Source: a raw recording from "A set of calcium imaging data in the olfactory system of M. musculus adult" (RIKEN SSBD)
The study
Two-photon GCaMP imaging of sensory neuron cell bodies, their axon terminals in glomeruli, and mitral/tufted cells in living mice. The collection compares activity during nasal airflow (natural breathing, artificial sniffing or continuous flow) and during odors at several dilutions.

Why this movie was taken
It is one odor trial of a series, enanthaldehyde 1:100 (dilution inferred from the file name), in a tracheotomized mouse with artificial sniffing, one cycle per 0.6 s (inferred). GCaMP3 (brighter when calcium rises) reports mitral/tufted cells, inferred to be dendrites in glomeruli. Both panels show the same 509 x 509 µm field. Left: fluorescence in gray, fixed contrast. Right: dF/F against the mean of 48-53 s; black no change, red +30%, yellow +80%, white +150% or more, blue -25%, cyan -50%; blurred, detector offset not subtracted. 88 frames, 0.429 s apart, cover 39.9 to 77.3 s of an 81 s recording. Odor times are not recorded; onset near 55 s is inferred from signal timing in sampled trials, and the end is unknown. A 3-frame running mean blurs timing, sniffs are not resolved, fast flicker or banding may be aliasing, and motion and bleaching are uncorrected.

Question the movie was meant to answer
Does mitral/tufted calcium change around the inferred odor time, and if so where, in which direction and for how long?

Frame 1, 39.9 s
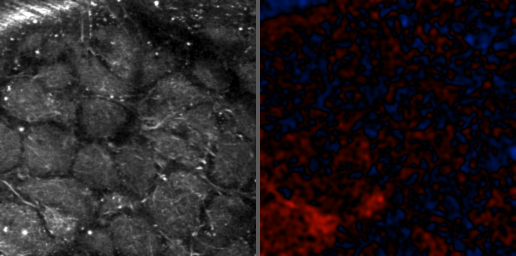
This is the glomerular layer of a living mouse olfactory bulb, where GCaMP3 in mitral/tufted cells outlines rounded glomeruli, many roughly 70-110 µm across, filled with fine dendritic tufts. Brighter strands between and within them are probably thicker dendrites, and the dark gaps probably hold unlabelled juxtaglomerular cells and vessels. From other work, each glomerulus collects axons from sensory neurons expressing one odorant receptor. Their glutamate excites the tufts directly and through external tufted cells, while periglomerular, short-axon and granule cells inhibit them. Sensory neurons can also respond to airflow itself, so artificial sniffing may drive some glomeruli without odor. Enanthaldehyde, a seven-carbon aldehyde, will test which glomeruli gain or lose calcium against that background.

About 15 s before the inferred odor onset, most tufts sit close to their 48-53 s calcium level, with only fine-grained noise in dF/F. The exception is a wedge-shaped glomerulus at the end of a thick dendrite, where calcium is about 17% high, together with that dendrite (about 15%), a small patch of tufts nearby (about 13%) and, weakly, the glomerulus on the dendrite's other side (about 6%). Because the excess is confined to particular glomeruli, uniform bleaching is an unlikely cause. Spontaneous or airflow-driven activity that later subsides is plausible, but a slight focus shift could also contribute, and one frame cannot separate these.

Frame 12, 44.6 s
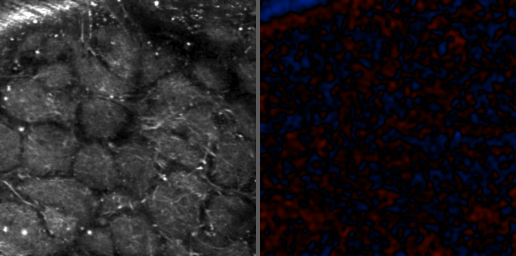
The mitral/tufted tufts that held extra calcium have returned to the level they keep just before the odor, so that activity was a passing event. The wedge falls from about 17% to 6% and the small patch from 13% to 4% within about a second, the weaker excess across the thick dendrite is gone by 40.8 s, and by 44.6 s none of them stands out from the noise. A fall this quick fits calcium being pumped out after a burst ends, with GCaMP3 unbinding and the running mean both stretching it; the burst's start was not recorded.

Brief tissue movement around 40.8-42.5 s produces paired gains and losses along dendrite edges, unlike the earlier excess that filled whole glomeruli. This favours calcium over a focus shift without excluding one. Probably the tufts fired together through spontaneous, external tufted cell-driven bursting or airflow input. Glomeruli can therefore change by this much without odor, so a convincing odor response must be larger, longer or better timed.

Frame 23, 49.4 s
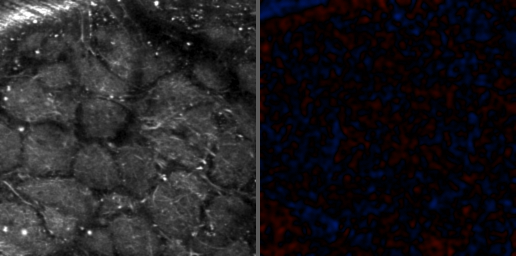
Mitral/tufted tufts stay near their resting calcium, and no glomerulus develops a lasting gain or loss. Weak excess calcium appears in a broad oval glomerulus around 46.3-46.8 s, is largely gone by 47.6 s, and is smaller than the earlier burst. It could be a brief, weak version of the same spontaneous or airflow-driven firing, but it barely exceeds the flicker between frames.

Between 46.8 and 48.5 s, fine paired gains and losses pass across successive rows of glomeruli, ignoring their borders, with patches near the thick dendrites. Tissue movement sampled at different points of the scan explains this better than a calcium wave, perhaps from breathing or pulse.

The quiet at 49.4 s is partly built in, because this moment belongs to the 48-53 s reference. Still, the tufts are not visibly drifting, so airflow alone, at this resolution, is not imposing a sustained change. That leaves a fairly steady background for judging the odor.

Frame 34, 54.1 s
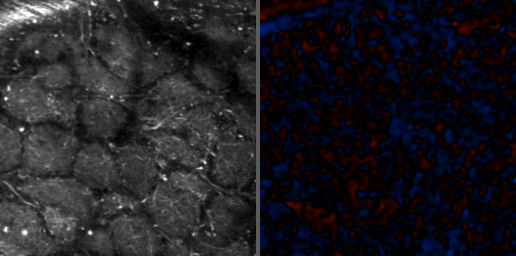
Mitral/tufted tufts are still at rest, and no glomerulus shows a lasting gain or loss of calcium just before the inferred odor onset. At 54.1 s this is more informative than at 49.4 s, because the moment lies just after the 48-53 s reference and its quiet is not built in.

The glomeruli beside the thick dendrite that held the earlier burst waver most: slightly low at 49.4 s, faintly high around 51.1-51.9 s, low again at 53.2 s, and patchily high at 54.1 s. These swings are far weaker than that burst and barely exceed the general flicker. They could be small fluctuations in tuft firing, or sniff-linked input aliased by the slow sampling. Tissue movement probably contributes too, since the latest gain partly follows the dendrite's edge.

Nothing here marks odor arrival. A true response should fill whole glomeruli and outlast this wavering.

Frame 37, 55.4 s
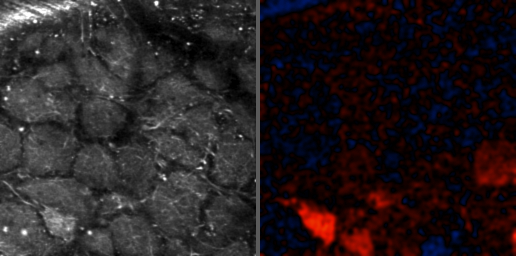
Mitral/tufted tufts in a few glomeruli now gain calcium sharply, probably the start of the enanthaldehyde response. Between 54.9 and 55.4 s, the wedge-shaped glomerulus at the end of the thick dendrite rises roughly 30%, and a close neighbour about 20%. A small patch nearby rises about 6% and a well-separated glomerulus at the far edge of the field, some 350 µm away, about 10%. The wedge brightens throughout while its outline stays put, which argues against movement.

The wedge belongs to the region that burst and wavered earlier, so its rise alone could be spontaneous. A distant glomerulus joining in the same sampling step favours a shared odor input: sensory axons releasing glutamate, probably amplified by external tufted cells. Calcium also rises along the process entering the wedge, perhaps from spikes spreading through a dendrite.

One central glomerulus may gain faintly from 54.9 s, barely above noise. Most others stay near rest, and no clear suppression has appeared. The running mean blurs the exact onset.

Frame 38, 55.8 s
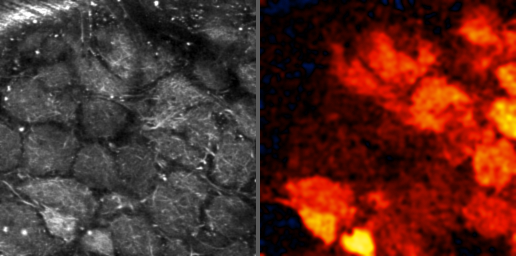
Mitral/tufted tufts across much of the field now gain calcium together, making an odor response far more likely than a local burst. The wedge rises to about 65%, and its close neighbour overtakes it at about 90%. Several glomeruli at the far edge reach roughly 40-70%, and a large glomerulus that was flat one sample earlier jumps to about 40%. Whole glomeruli fill while their outlines stay put, so movement explains little.

Enanthaldehyde probably activates many receptor types at this strength, with external tufted cells amplifying the sensory axons' glutamate. A band of neighbouring round glomeruli gains little, including the one that rose faintly from 54.9 s, so the response is broad but selective. No glomerulus shows clear suppression.

The earlier leaders all lie on one side of the field, so row-by-row scanning may explain part of their lead. It cannot explain all: the broad glomerulus beside the wedge, in overlapping rows, rises only now, to about 35%. Weaker or slower drive probably delayed it.

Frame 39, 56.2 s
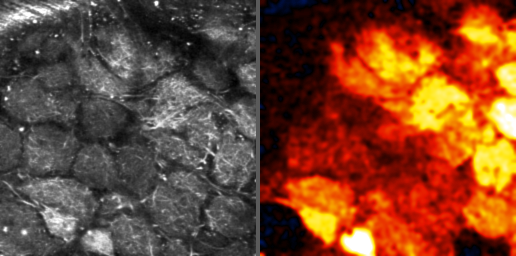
The mitral/tufted response to enanthaldehyde is still growing, and the ranking among glomeruli is largely kept. The large glomerulus rises from about 40% to roughly 85%. The wedge gains less, to about 90%, while its close neighbour and one at the far edge approach 150%, the top of the display. Continued glutamate release with external tufted amplification probably sustains the climb, though GCaMP3 and the running mean also stretch it.

Several round glomeruli that gained little before now rise to roughly 15-30%, more in some than others. Weak receptor activation could produce this, but scattered or out-of-focus light from active neighbours could contribute. The darkest central glomeruli change least, perhaps because odor drive is weak or local inhibition holds them down.

The corner glomerulus bordering the wedge stays close to rest despite its active neighbour, so the response remains selective. Its small dips are no larger than the background flicker, so suppression is not established.

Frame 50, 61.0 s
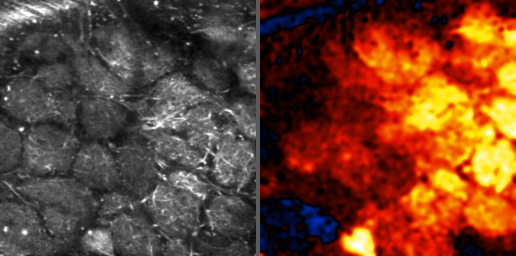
The mitral/tufted response to enanthaldehyde peaks near 56.7 s and then splits: most glomeruli lose part of their calcium, a few keep climbing, and one falls below rest. The wedge peaks earliest, near 90% at 56.2 s, falls to about 45% by 57.1 s, drops below rest by 58.0 s and stays about 10% low through 61.0 s. The corner glomerulus dips about 4-5% around 57.5-59 s without first activating, then only about 2%, close to the noise; its suppression is weak. The broad glomerulus beside the wedge peaks near 60% and returns almost to rest.

The large glomerulus eases from about 115% to 85% and the one beside the dark vessel from 90% to about 50%, while the wedge's close neighbour and the far-edge glomeruli remain strongly active, so odor probably persists. A small glomerulus on their side climbs late, from about 25% to 85%, while weakly activated central ones peak near 57 s, then partly fade.

In other work, mitral/tufted suppression was nearly always matched by reduced glutamate onto the tufts (PMC8059884), so the wedge may be losing sensory or external tufted input. Delayed inhibition through periglomerular or short-axon cells, or post-burst depression, is also possible. The wedge's loss fills the glomerulus and lasts seconds, arguing against movement alone.

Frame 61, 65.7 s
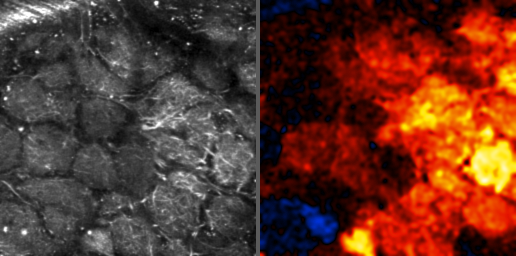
Most activated mitral/tufted tufts are slowly losing calcium, but the drive has not stopped. The large glomerulus falls from about 85% to 65%, and the wedge's close neighbour from about 120% to 80%. The weaker glomerulus beside the dark vessel slips from roughly 47% to 26%. Two far-edge glomeruli also fall, one of them by half, from about 105% to 50%, whereas the most persistent one still holds about 95%. Two central round glomeruli settle near rest, while a weakly active pair keeps roughly 13%.

The earlier burst emptied within about a second, so a decline lasting nearly five seconds suggests continuing, weakening input. Sensory neuron adaptation, presynaptic inhibition of their terminals or a falling odor concentration could each cause it; in other work, glomerular habituation to a 30 s odor was traced mostly to the sensory neurons (PMC4585128). The unequal rates argue against bleaching as the main cause.

The wedge sinks further, from about 10% to 15% low, and the corner stays only about 3% low. In the wedge, suppression lasting at least seven seconds and still deepening makes simple post-burst depression less likely and favours sustained inhibition or reduced input.

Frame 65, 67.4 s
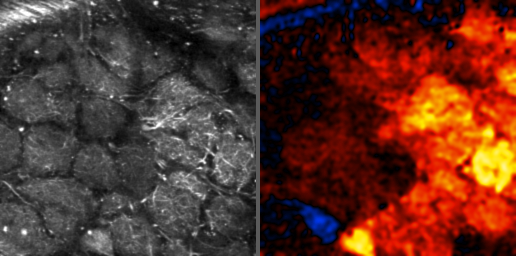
Mitral/tufted activity changes little, except that the faint dip in the corner glomerulus fades while its neighbour stays held down. The corner, about 3% low through 65.7 s, turns patchy by 67.0 s and is at rest by 67.4 s, apart from a low rim beside the thick dendrite. The adjoining wedge remains about 15% low. The corner's change is near the noise, so any return of tonic firing there, through weaker inhibition or recovering sensory input, is tentative. The wedge's failure to follow suggests that the strength or source of suppression differs between these glomeruli.

Excitation shrinks slightly: the strongest far-edge glomerulus eases from about 95% to 85%, and the weakly active central pair stays near 10%. The large glomerulus and the wedge's close neighbour hold at about 60% and 80%, so substantial drive continues.

Paired gains and losses along the bright streaked tissue bordering the glomeruli at 67.4 s indicate movement, which may shape the corner's residual rim.

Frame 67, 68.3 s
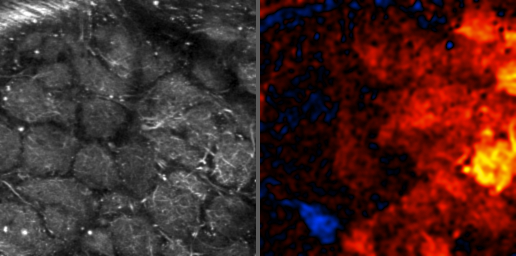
Excitatory drive to most responding mitral/tufted tufts is now collapsing, after some ten seconds of slow decline. Within 0.9 s, the wedge's close neighbour falls from about 80% to 25%, and the large glomerulus from about 60% to 25%. The glomeruli around them lose roughly half of their excess. Such a shared, rapid fall in separate glomeruli, with outlines in place, probably marks odor removal: sensory axons release less glutamate and external tufted amplification subsides, letting calcium clear about as fast as after the early burst.

Several far-edge glomeruli resist. The strongest eases only from about 85% to 65%, and two beyond the dark vessel stay near 60% and 40%. Their receptors may still respond to residual odor, or their tufts may sustain firing longer.

The wedge stays about 15% low although its close neighbour has lost most of its activity, so ongoing inhibition from that neighbour alone is less likely, though slow inhibition could outlast its source. The corner remains near rest. Faint patchy dips in central glomeruli are too close to flicker to call suppression.

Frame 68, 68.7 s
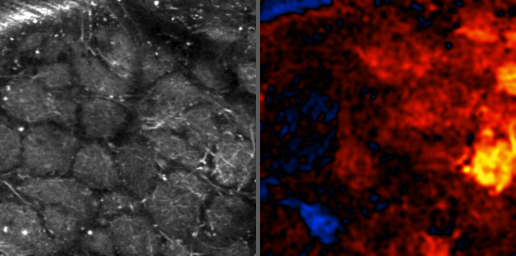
Mitral/tufted tufts are emptying of calcium at different rates, so the end of the response is as glomerulus-specific as its start. The wedge's close neighbour falls from about 25% to 10%, and the small glomerulus beside the strongest far-edge one drops from about 30% to 7%. The large glomerulus eases only to about 20%. The strongest far-edge glomerulus stays near 70%, and another far-edge one near 60%. Indicator unbinding and the running mean should slow all of them similarly, so this persistence probably reflects continued firing: lingering odor on a sensitive receptor, or sustained tuft excitation.

The wedge remains about 15% low even though its close neighbour is now nearly silent, further weakening direct inhibition from that neighbour as the explanation. Faint dips of about 2% now spread through adjoining glomeruli that responded little, possibly mild suppression after the odor. However, a stronger apparent loss along the bright streaked border suggests tissue movement, so these dips need to persist before they count.

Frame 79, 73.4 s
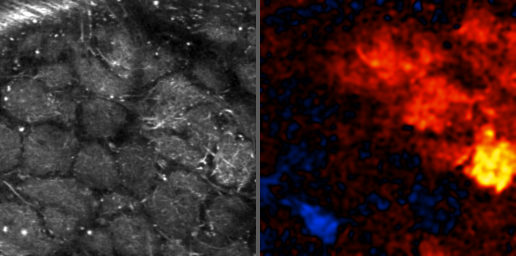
Some mitral/tufted glomeruli are regaining calcium while their neighbours empty, so the aftermath is more than passive clearance. From the low just after the collapse, the glomerulus beside the dark vessel climbs from about 15% to 25-30% and the large glomerulus from about 20% to 30%, mostly by 71.7 s. The strongest far-edge glomerulus also rises, from about 65% near 70 s to 80%. Meanwhile another far-edge glomerulus drops from about 60% to 25%, and the last active central one fades from 13% to near rest.

Renewed firing could come from relief of inhibition, recovering sensory terminals or lingering odor. Tissue shift may contribute: a process beside the strongest glomerulus fades out by 71.7 s, probably because it slides from view, and the bright streaked border flickers. Opposite changes in nearby glomeruli make movement an incomplete explanation.

The strongest glomerulus probably still receives excitation. The wedge remains about 15-20% low, now for some 15 s, favouring lasting inhibition or reduced input. The other faint dips thin and shift, so suppression there remains unconvincing.

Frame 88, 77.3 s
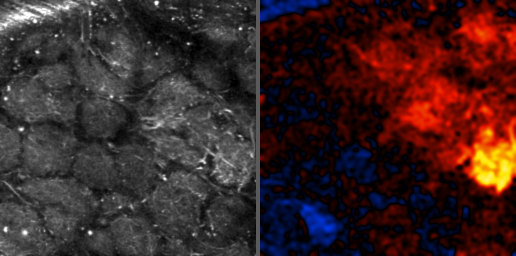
Mitral/tufted activity is still winding down unevenly more than 20 s after the inferred odor onset. The glomerulus beside the dark vessel gives up part of its regained calcium, falling from about 30% to 18%, with the largest step in the final sample. The large glomerulus keeps about 25-30%, so the rebound outlasts the record in one and weakens in the other. Apparent shifts along the bright streaked border from 76.0 s, as a process slides back into view beside the strongest glomerulus, suggest tissue movement that may exaggerate this fade.

That strongest glomerulus stays near 75-80%, probably through lingering odor or self-sustained tuft excitation. The wedge remains about 16-18% low, now for some 19 s. The corner dips about 4% at 77.3 s, but one sample cannot establish renewed suppression, and a central glomerulus is only about 5% low.

Enanthaldehyde thus probably evokes selective excitation lasting seconds to over 20 s, plus local suppression. Without a no-odor trial, the odor link rests on timing, and neither recovery is complete.

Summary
In olfactory glomeruli, sensory axons release glutamate onto mitral/tufted dendrites; external tufted cells amplify this drive, and local interneurons restrain it. The wedge glomerulus held about 17% extra calcium at 39.9 s, and the corner about 6%; both lost most of it within about a second, then stayed near rest through 54.1 s. From about 55.4 s, tufts in a few glomeruli gained calcium, and by 55.8-56.2 s the rise was broad but selective. Most glomeruli peaked near 56.7 s, some at or above the 150% display limit. The wedge rose to about 90%, then fell below rest by 58.0 s; the corner dipped only 3-5% without activating first. At 61.0 s, strong excitation and local suppression coexisted. Excitation declined slowly, then collapsed in most glomeruli at 67.4-68.7 s, probably at odor removal. The wedge stayed about 10%, later 15-18%, low. Two glomeruli rebounded modestly after about 69 s. At 77.3 s, one far-edge glomerulus still held about 75%.

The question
Yes, calcium changes around the inferred odor time, in both directions. Increases begin near 55.4 s, spread across about three quarters of the field by 56.2 s, and last from about two seconds (wedge) to beyond 77.3 s (strongest far-edge glomerulus). A clear decrease occupies the wedge for about 19 s without recovery; the corner's is small and near noise. Frames at 54.1, 61.0, 68.3 and 77.3 s show rest, mixed response, decline and persistence. A second trial with the same odor repeats the onset, the wedge's reversal, the corner's small dip, the collapse near 68 s and the persistent far-edge glomerulus, which strengthens the odor link. The answer remains partial: odor times are inferred, no blank trial is shown, recovery is incomplete, and motion, the display limit and the unsubtracted offset (which makes changes look smaller) limit exact sizes.

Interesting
1. The wedge and corner, the two glomeruli that went low, were also active together at 39.9 s. They may share a tonic or airflow-driven drive that odor removes. Confidence is low: this burst was absent from the repeat trial, yet suppression recurred there. Blank trials and naris occlusion, with baseline activity compared against suppression, could test this.

2. The wedge switched from excitation to lasting suppression within about two seconds, and stayed low after its close neighbour emptied. Reduced sensory or external tufted input, or slow distributed inhibition, could explain it; in other work, mitral/tufted suppression nearly always came with reduced glutamate onto the tufts (PMC8059884). The reversal is convincing and recurs in the repeat; its cause is not known. Imaging glutamate or sensory terminals in the same glomerulus, with local GABA receptor block, would separate these.

3. The strongest far-edge glomerulus dipped only from about 85% to 65% while others collapsed, then regained about 80%. A sensitive receptor detecting residual odor, or self-sustained tuft excitation, could do this. Persistence is clear; mechanism is uncertain. A dilution series with measured odor concentration, plus sensory terminal imaging, could distinguish them.

